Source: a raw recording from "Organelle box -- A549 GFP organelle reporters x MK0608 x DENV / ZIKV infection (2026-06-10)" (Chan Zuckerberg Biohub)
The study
Live human A549 lung adenocarcinoma cells, each well carrying one GFP organelle marker and one mCherry virus reporter, are filmed in 3D every 6 h on a spinning-disk confocal. Wells are uninfected or infected with the virus matching the reporter (dengue or Zika), and receive MK-0608, which blocks viral genome replication, or DMSO vehicle.

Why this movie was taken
It is one field of well C3, dengue virus with DMSO, from a set that also has uninfected and drug-treated wells. Top left: GFP-G3BP1, a stress granule marker. Top right: label-free phase, one plane. Bottom left: mCherry pAL40, a dengue infection sensor; from general knowledge, such sensors are anchored in the endoplasmic reticulum and move into the nucleus when cut by the viral protease. Bottom right: merge, GFP green, mCherry magenta. Four frames, at 0, 6, 12 and 18 h after the first; filming began a few hours after virus was added, dose not given. 0.352 µm per pixel. GFP is a maximum projection that may not span the cells' whole depth; gamma is 0.7, and the brightest parts can saturate. Bleaching, drift and focus are uncorrected, and cells can move, divide or detach unseen between frames.

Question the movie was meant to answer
Do the distributions of G3BP1 and of the sensor, and the cells themselves, change over 18 h in this dengue-infected, vehicle-treated well, and if so, when and in which cells?

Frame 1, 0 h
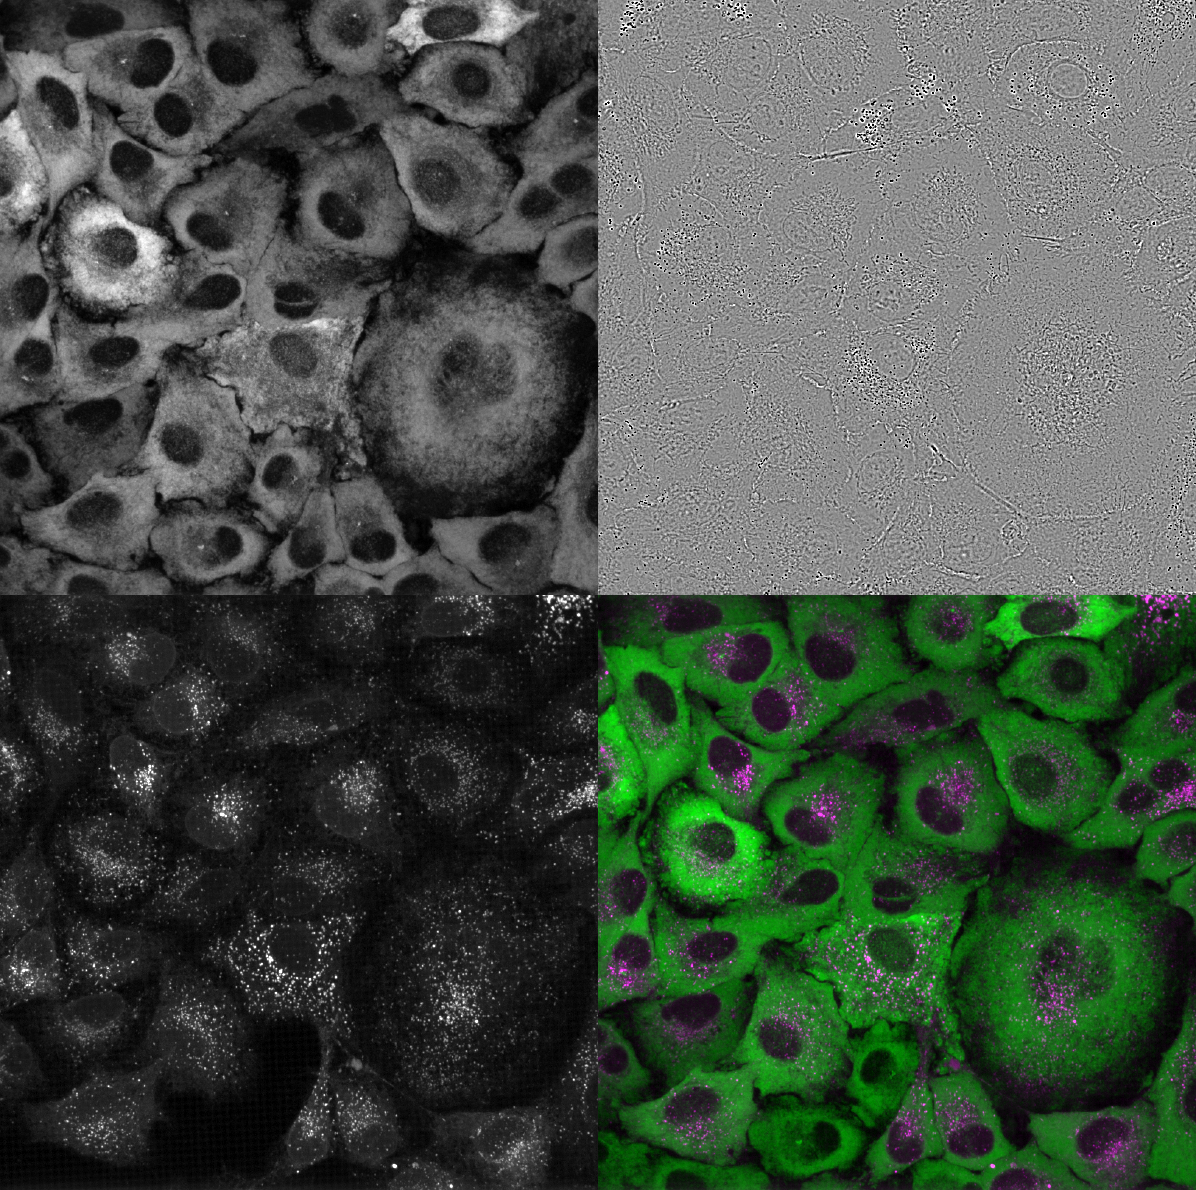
These A549 cells are a near-confluent epithelial monolayer in which G3BP1 is still in its resting state: an RNA-binding protein spread through the cytosol and largely kept out of the nuclei. When stress stalls translation, G3BP1 normally condenses with untranslated mRNA into stress granules. Here I see no field-wide granules, only a few small bright specks beside some nuclei, which uninfected cells carry too, so they are no stress response.

Dengue replicates on ER membranes, where its NS2B-3 protease should also cut the sensor and release mCherry to the nucleus. With vehicle alone, nothing blocks viral genome replication, so the test is whether nuclei light up and whether G3BP1 reorganises.

So far no nucleus stands out. The sensor lies mostly in cytoplasmic puncta, often clustered beside the nucleus, over a faint haze; the puncta are probably mCherry accumulated in lysosomes, which it resists. The weak signal in some nuclei is no stronger than in uninfected cells, so it is probably baseline leak or out-of-focus haze; a trace of early cleavage would be hidden in it. A few cells near the lower edge show almost no sensor, so they could not report infection.

The cells differ already: a few are G3BP1-rich, one is giant with a lobed or multiple nucleus and probably polyploid, and a central ragged-edged cell has grainy G3BP1 and coarse sensor puncta, possibly stressed or dying.

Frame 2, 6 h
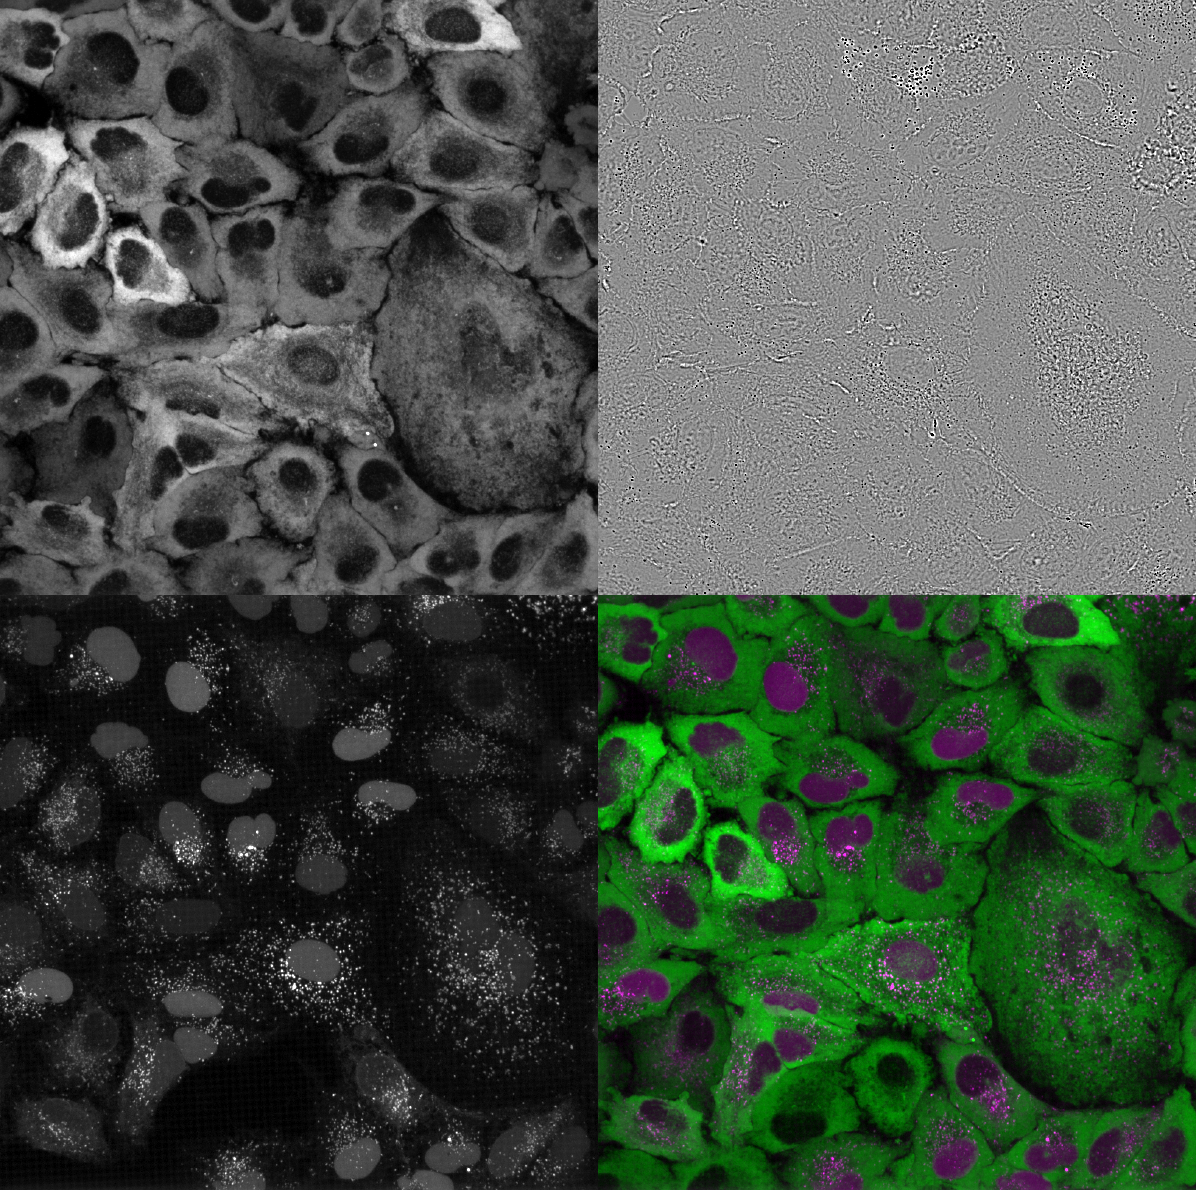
Dengue's protease is now probably active in many cells: sensor mCherry, no stronger in nuclei than uninfected baseline at 0 h, now rises clearly above it in about half of them. Nuclear entry implies cleavage from the ER membrane, and so translated viral polyprotein. Uninfected cells filmed the same way keep dark nuclei, which argues against leak or division. Dengue-infected U2OS cells with a comparable sensor began nuclear transfer about 8 h after infection (PMC9640912), which fits. The response is uneven: the giant cell's nucleus is only weakly labelled and a few others stay dark, reflecting later infection, no infection or low sensor.

Several nuclei have become kidney-shaped or lobed, with a hazy, slightly G3BP1-poor zone in the hollow. Uninfected A549 cells also show such nuclei, so crowding, division or this cell line's nuclear instability is enough to explain them and the shape alone does not mark infection; one cell without sensor has a similar nucleus.

G3BP1 remains diffuse without widespread granules; only two isolated bright condensates sit in a small process beneath the ragged central cell. That is expected if dengue restrains granule assembly, though absent stress would look the same. The ragged cell, which I thought might be dying, remains spread with a sensor-positive nucleus.

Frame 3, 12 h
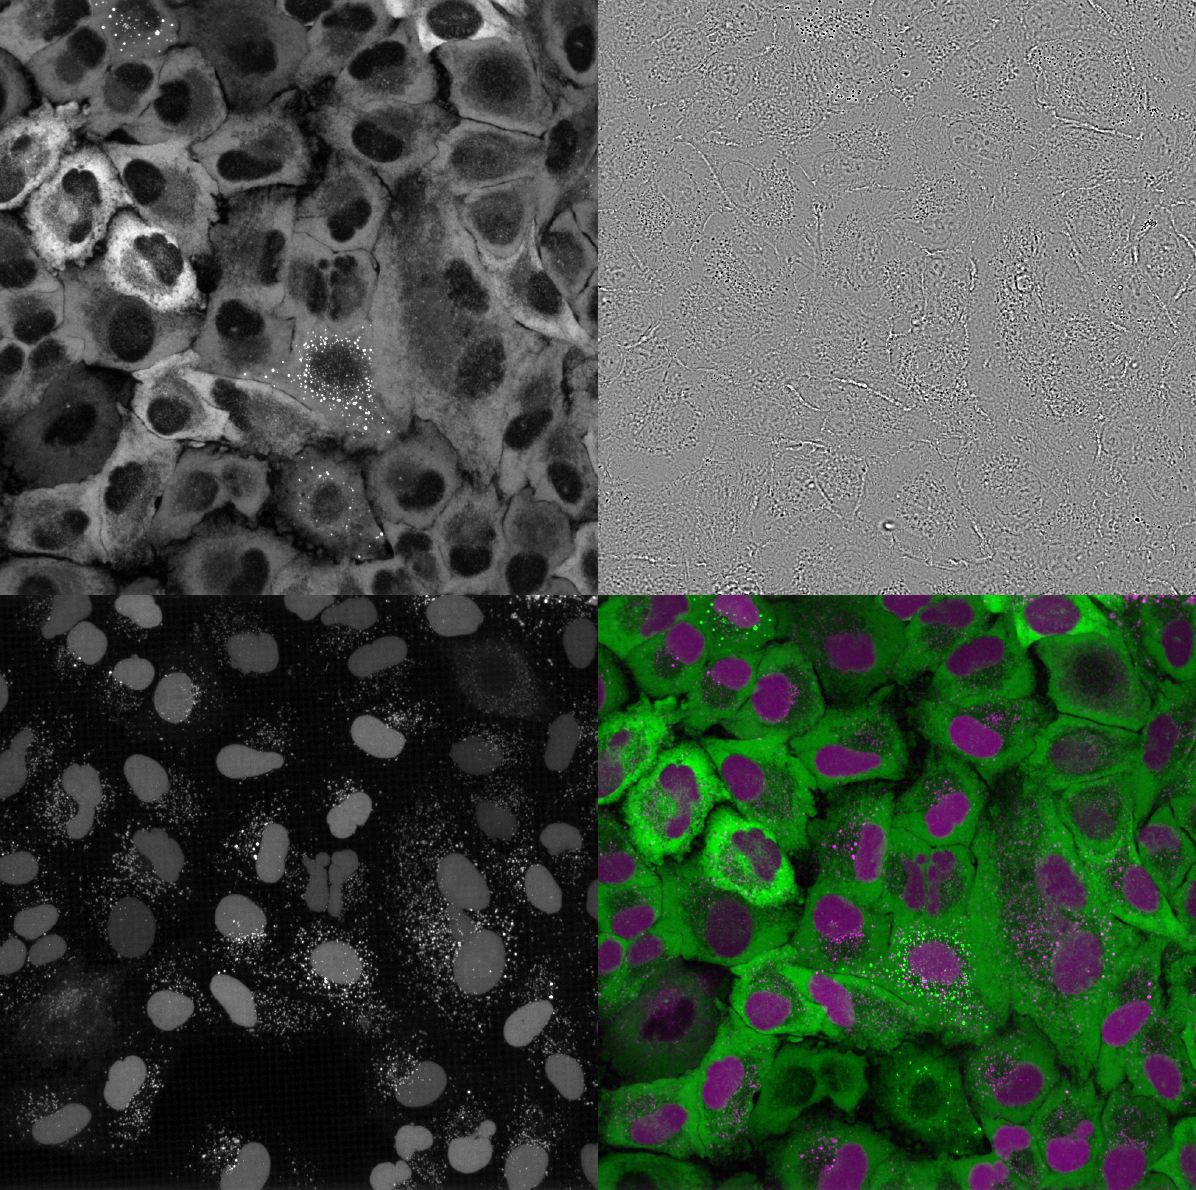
Most of the monolayer now appears productively infected: cleaved sensor fills the large majority of nuclei, including two distinct nuclei in the giant cell, and typical nuclei are about twice as bright as at 6 h. The cytoplasmic haze has faded, as the ER-anchored pool is probably consumed; uninfected cells keep theirs, so bleaching is not enough. A few cells hold out. Two keep the haze and dark nuclei, suggesting uncut sensor and later or no infection.

G3BP1 condensates have appeared, but clearly in only three cells. The once ragged central cell has dozens around its nucleus and a smooth, dimmer cytosol, as if G3BP1 has been drawn out of solution. A cell at the upper edge has fewer; both have sensor-positive nuclei, so infection does not absolutely prevent assembly. Viral double-stranded RNA could act through PKR to form stress granules, or through RNase L, which in A549 cells given synthetic double-stranded RNA makes small G3BP1-containing bodies without PKR or eIF2α phosphorylation (PMC7008361). The third lacks sensor, so its infection status is unknown. Transient granules could be missed between frames.

Nuclear indentation is now widespread, and one nucleus is split into lobes and small fragments, but uninfected cells show the same by this age, so deformation in a crowding monolayer or faulty division is enough to explain it. Cells keep multiplying: the field holds about fifty nuclei, up from about thirty-five at 0 h. The central cell remains attached and spread.

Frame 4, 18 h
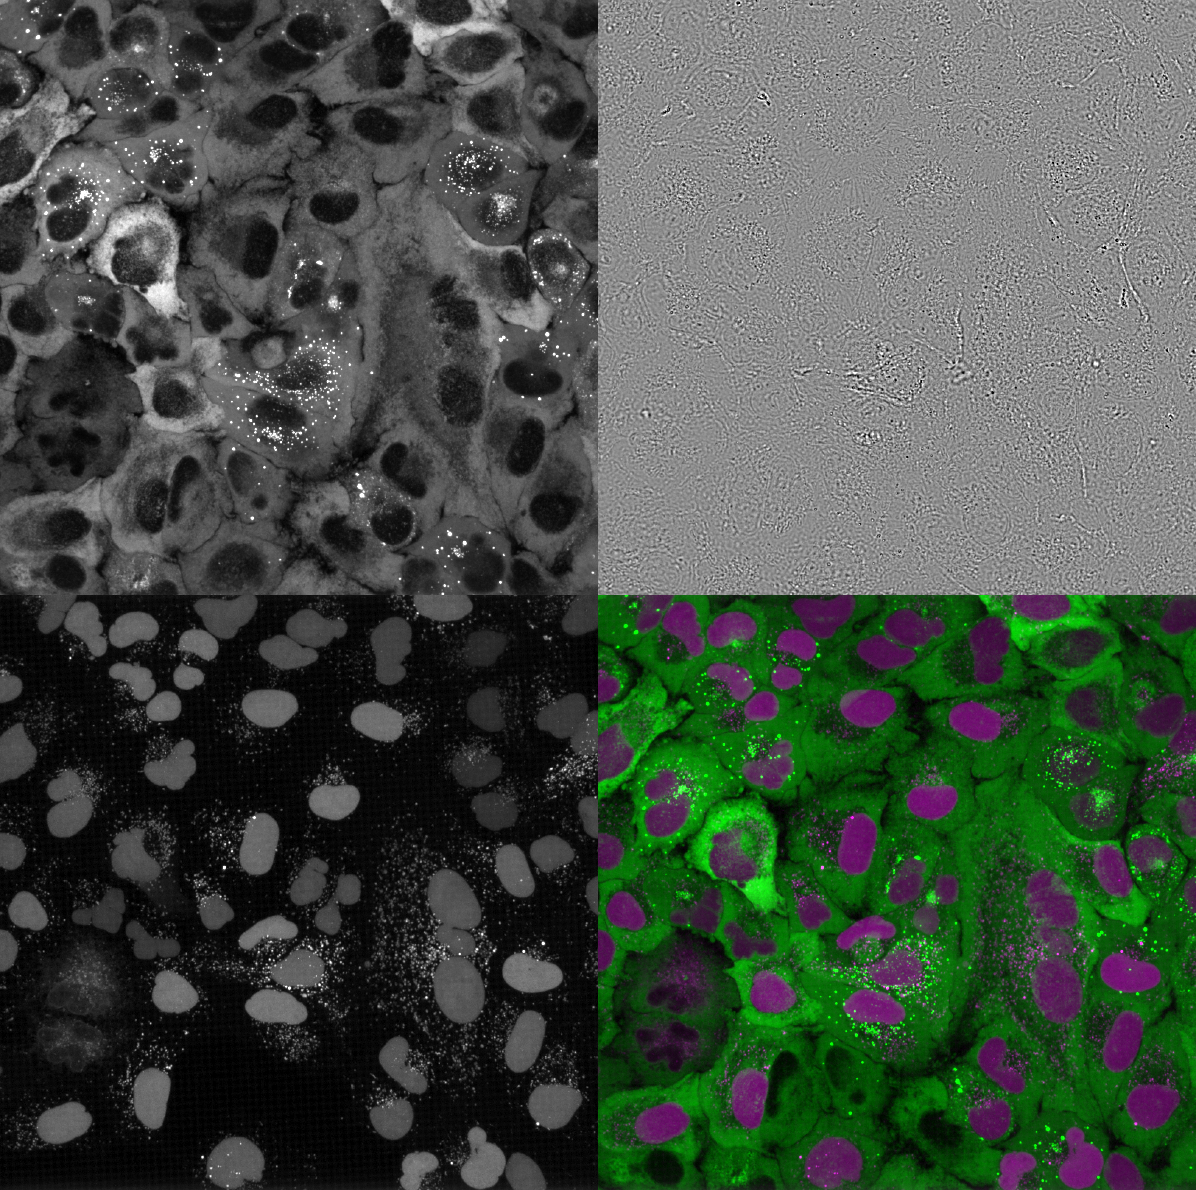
G3BP1 condensation has spread from three cells to at least twenty, roughly a third of the field, while cleaved sensor already filled most nuclei at 12 h. It therefore seems to lag protease activity by hours and varies between cells. Matching uninfected fields show no such spread at this time, so culture stress alone is unlikely. The route is open. Viral double-stranded RNA may activate PKR and phosphorylate eIF2α, giving stress granules; but in Huh7 cells dengue repressed host translation with basal eIF2α phosphorylation and no granules (PMC5225315). Flavivirus infection also makes RNase L bodies, which are small G3BP1-containing condensates (PMC11234502), and G3BP1 alone cannot tell them apart.

The central cell has granules again or still, now with similar ones around an adjacent nucleus. Two neighbours to the right of the giant cell's upper end, whose nuclei carry only weak sensor, have also assembled granules, so sensor brightness does not predict the response. Nor does G3BP1 abundance alone: one G3BP1-rich cell remains diffuse, as does the sensor-positive giant.

The G3BP1-poor holdout at the left probably divided unseen: where one nucleus lay, two hazy areas separated by a gap now contain lobed, sensor-poor nuclei, consistent with uncut sensor and cycling. The monolayer persists without mass death and is more crowded, with about sixty nuclei.

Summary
Dengue translates its genome on ER membranes, and its protease should release the ER-anchored sensor's mCherry into nuclei. G3BP1 reads out a host response, condensing with RNA when translation stalls or viral RNA is sensed. At 0 h, these A549 cells held mainly cytoplasmic sensor, nuclear signal no stronger than in uninfected cells, and diffuse G3BP1. By 6 h, sensor had risen in about half the nuclei, implying viral polyprotein was being made. By 12 h, the large majority of nuclei were positive, the cytoplasmic haze had faded, and three cells clearly carried G3BP1 condensates. By 18 h at least twenty did, roughly a third. Protease activity thus seems to precede G3BP1 condensation by hours, possibly because viral double-stranded RNA eventually activates PKR or RNase L. A few cells kept weak or dark nuclei, and a G3BP1-poor holdout probably divided. The monolayer kept growing, from about thirty-five to sixty nuclei, without mass death.

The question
Yes, all three changed. The sensor changed first and most widely, becoming nuclear in about half the cells by 6 h and in most by 12 h. G3BP1 changed later, condensing clearly in three cells at 12 h, including the central one, and at least twenty at 18 h. These include cells with strong, weak or no detectable nuclear sensor, whereas the giant cell became sensor-positive but stayed diffuse. The order is clear across the population. In two uninfected vehicle fields, nuclei stayed dark and no condensates spread. In two dengue fields with MK-0608, nuclear sensor came roughly 6 h later and was weaker, and condensates stayed rare, though one treated field had a granule-bearing cell at 0 h. Both sensor release and spreading condensation therefore fit dengue replication. Nuclear lobing does not: it also became widespread in the uninfected fields. Six-hour gaps prevent secure tracking and could miss transient granules, and only a few fields, from single wells, were compared.

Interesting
1. Nuclei become kidney-shaped or lobed around a hazy, G3BP1-poor zone, but uninfected cells do so as well, so crowding or faulty division is the simpler cause. Flaviviruses do gather ER into perinuclear replication compartments (PMC10754076), which could still add to it. Measuring nuclear shape across all wells, with NS3, double-stranded RNA and lamin staining and the companion SEC61B wells, would test it.

2. At 18 h, G3BP1 condensates take two forms, sometimes in one cell: scattered, larger granules, and dense clusters of fine grains beside or around nuclei. They might be stress granules, RNase L bodies, or G3BP1 gathered at replication sites. I am moderately sure of the difference, unsure of its meaning. Faster imaging, double-stranded RNA and PABPC1 staining, and PKR and RNase L knockouts would help.

3. Granule-bearing cells often adjoin one another, as around the central cell and near the giant. They may be sisters sharing infection history, or neighbours exchanging virus or signals. Confidence is low, since clustering could be chance. Lineage tracking and spatial statistics across fields would test it.

